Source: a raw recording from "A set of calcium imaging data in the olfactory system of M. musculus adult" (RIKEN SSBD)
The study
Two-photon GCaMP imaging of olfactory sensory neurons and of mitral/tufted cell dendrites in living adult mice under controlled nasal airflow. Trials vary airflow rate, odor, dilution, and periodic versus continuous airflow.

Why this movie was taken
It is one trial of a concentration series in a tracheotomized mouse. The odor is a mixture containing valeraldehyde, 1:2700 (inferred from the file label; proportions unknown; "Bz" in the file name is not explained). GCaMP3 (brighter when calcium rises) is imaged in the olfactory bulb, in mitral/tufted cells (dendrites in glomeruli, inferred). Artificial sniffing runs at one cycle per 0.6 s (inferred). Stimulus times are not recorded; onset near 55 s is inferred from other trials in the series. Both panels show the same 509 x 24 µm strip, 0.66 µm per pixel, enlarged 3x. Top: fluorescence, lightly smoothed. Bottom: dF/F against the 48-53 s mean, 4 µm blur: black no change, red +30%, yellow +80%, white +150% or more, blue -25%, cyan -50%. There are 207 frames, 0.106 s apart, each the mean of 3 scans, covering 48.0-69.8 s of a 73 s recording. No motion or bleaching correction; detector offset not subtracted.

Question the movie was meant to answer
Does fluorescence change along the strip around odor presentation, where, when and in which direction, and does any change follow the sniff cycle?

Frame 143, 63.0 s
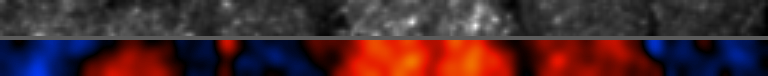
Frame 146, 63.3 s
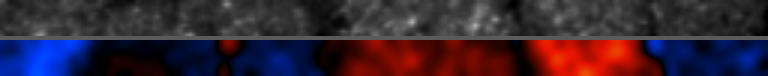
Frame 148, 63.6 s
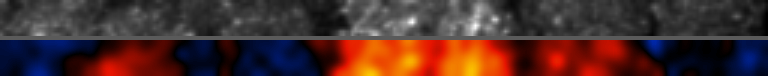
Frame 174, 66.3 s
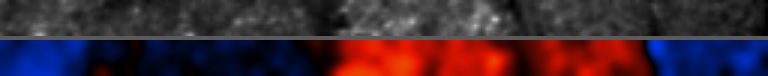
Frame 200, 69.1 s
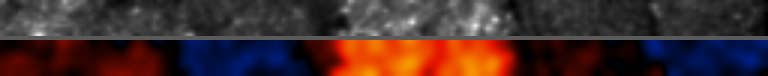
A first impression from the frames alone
Slow sniff-locked after-excitation in the glomerulus whose odor response faded fastest. Seen: the leading glomerulus peaks near 120% at 55.6 s, fades to pulses of about 40%, and falls to about 10% below baseline by 62.2 s. It then rebuilds over several cycles (6, 35, at least 45, 56, 67, 69%), crests near 64.8 s and still pulses at about 43% at 69.6 s. The sustained glomerulus, with the larger odor response, stays at or below baseline. The late state is several times the pre-odor rhythm, so a plain return of airflow drive does not explain it. Inference: the silent interval and slow build-up look like two processes, one exciting and long-lasting, one suppressing and cleared sooner. In a mixture, one component could antagonize a receptor that another activates, and faster clearance of the antagonist would unmask lingering agonist. Receptor antagonism by mixture components is established in other work. Receptor after-discharge, recovery from desensitization with residual odor, release of periglomerular inhibition, or an airflow change at odor offset are alternatives.

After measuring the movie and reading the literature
A glomerulus reawakens after odor near resting-rhythm timing
In one recording, one of six units of a mouse's olfactory bulb fell quiet about a second after a smell probably ended, then pulsed with each artificial sniff for at least seven seconds, about four times more strongly than before the smell and close to its pre-smell timing within the sniff; the cause is untested.

This is one event in one trial: of four glomerular units excited at odor onset, one was excited again afterwards. No repeat, blank, single-component or sensory-axon recording was available, so its cause is untested.

The event itself is real. The leading glomerulus peaks at 124%, adapts to pulses of 35-41%, drops to -10% at 62.16 s, rebuilds over five sniffs to 70% at 64.8 s and still reaches 43% at 69.55 s. Its cycle mean varied by 1.1% before odor. Frames are not duplicated, the tissue does not shift, and the signal ends at the glomerulus edge. Averaging three scans per frame cannot make a seconds-long rise in one unit. The sustained glomerulus stays near or below baseline.

Timing adds most. The leading glomerulus pulses at 176 degrees before odor, 83 during and 166 after, with late pulses 3.9 times the resting size. Pulses merely cut short by inhibition would begin at the usual time; instead their steepest rise moved from 98 to 350 degrees and back to 75. The late pulses are thus not the odor response continuing unchanged. They lie near resting timing, though their rise is 23 degrees early. A mechanical source is not shown: weak residual odor might also start later in the sniff. Nor is the return general: Rdim, which also rose after odor, shifted by 49 degrees.

L1, at the left edge, sinks to -29% and climbs with the leading unit; successive cycle steps correlate at 0.98, but over only five steps, and no other unit does so as well. The link ends near 65 s. This fits one selective suppression lifting from both, plus a longer drive in the leading unit. It supports the reader's two processes as a description. The receptor-antagonist mechanism is untested, and a version acting on one receptor explains the shared recovery poorly.

Airflow did not stop at offset, since L2sup pulses from 61.73 s, but a changed flow rate or carrier is open. The reader's title needs correction: L1 faded faster.

The nearest paper that I opened, PMC3578271, reports OFF responses, including in 2% of responding glomerular regions. Air-driven glomerular rhythms are also known (PMC13116878). What remains new is the sequence of excitation, dip and amplified return near resting timing. The probable source, Iwata et al. 2017, could not be read and may plot this trial. I rate it a new case of a known kind.

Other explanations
1. Receptor antagonist clearing faster than agonist (reader's idea), about 15%. FOR: mixture by label; antagonism in mouse sensory neurons is established (PMC7335155 abstract). AGAINST: L1 recovers with the same steps, so it would need to act on both receptors or through the circuit; late pulses lack odor-period timing. Untested: no component trials.
2. Residual odor at low concentration, with recovery from desensitization or depolarization block, about 25%. FOR: a weaker stimulus could start pulses later in the sniff, which would also explain the shifted rise; slow decline (exponential fit about 10 s). AGAINST: the sustained and right units, strongly odor-driven, stay at or below baseline in this trial; timing lands near the pre-odor value. The dilution series would test it; not available.
3. Changed flow rate or carrier at odor offset, about 10%. FOR: several units change together; no flow record. AGAINST a stop in airflow: L2sup pulses at 19 and 21% from 61.73 s with phase unchanged (-1 deg post against pre). That phase check is partly circular, since L2sup and L1 set the clock, but no whole-cycle stop fits pulses at 61.73 and 62.37 s.
4. Intrinsic rebound of mitral/tufted cells, about 5%. AGAINST: slow multi-sniff rise, still sniff-locked.
5. Motion, focus, bleaching or display artefact, under 2%.

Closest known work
Nearest: PMC3578271 (opened passages): OFF responses in juxtaglomerular neurons and in 2% of 91 responding glomerular regions; OFF latency follows odor duration. Same: excitation after odor offset. Different, and what is left as new: a glomerulus that is ON, dips, then rebuilds over several sniffs with pulses near resting timing; my passages do not show this.
PMC13116878 (opened passages): basal airflow-driven activity varies by glomerulus; cites Iwata 2017 for airflow responses in about half of glomeruli at sensory axons and about 80% at mitral dendrites. Same: air-driven baseline. Different: no post-odor amplification in the passages.
PMC7378796 (opened passages): sniff-locking of sensory and output neurons; no post-odor change in the passages.
PMC3610170 (opened passages): apparent offset responses in awake mice from sniff bursts; here sniffing is artificial and steady.
PMC8127944 (opened passages): cites excitatory rebound of tufted cells after inhibition; analysed to 1 s after plumes.
PMC8085013 (opened passages): antagonism depends on cell environment and stimulus duration; no matching time course.
PMC7335155 (opened): antagonism in mouse sensory neurons; no passage found on offset or rebound. It cites Inagaki et al. 2020, which I could not open.

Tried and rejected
- Top-panel dF/F gave about twice the lower-panel values; the display evidently subtracts a black level, so I used the decoded lower panel.
- An automatic choice of sniff period gave an aliased 0.6096 s; all phase values of a check are discarded. Phases use 0.5977 s, the joint best fit to L1 and L2sup, which makes their own return partly circular. With 0.5985 s the leading unit gives 131-135, 38, 107-116 deg: still nearer pre-odor than odor.
- Could averaging or excerpting produce it? Each frame averages 3 scans over 0.106 s, about 5.7 samples per sniff: it blurs but cannot create a seconds-long rise in one unit. The excerpt hides the last 3 s and other trials, so duration is a lower limit and repeatability unknown. The 48-53 s baseline sets the zero; slow drift could bias small negative values, not 40-70%.
- Truncated pulses as the whole cause of the odor-period phase: disfavoured by the rise timing.
- Correlation of smoothed 3 s curves (L1 1.00) is weak, since L2sup and sustained give -0.98 and -0.91; replaced by cycle steps: L1 0.98, right 0.76, Rdim 0.43, sustained -0.20, L2sup -0.70, n = 5.
- Phase during odor also moved in L1 (+100 deg) and Rdim (+66), at low amplitude; L1 returned, Rdim did not.
- Light spread between neighbors: rejected by the sharp edge and by intervening units with other traces.
- All 10 searches used; a further one was refused.

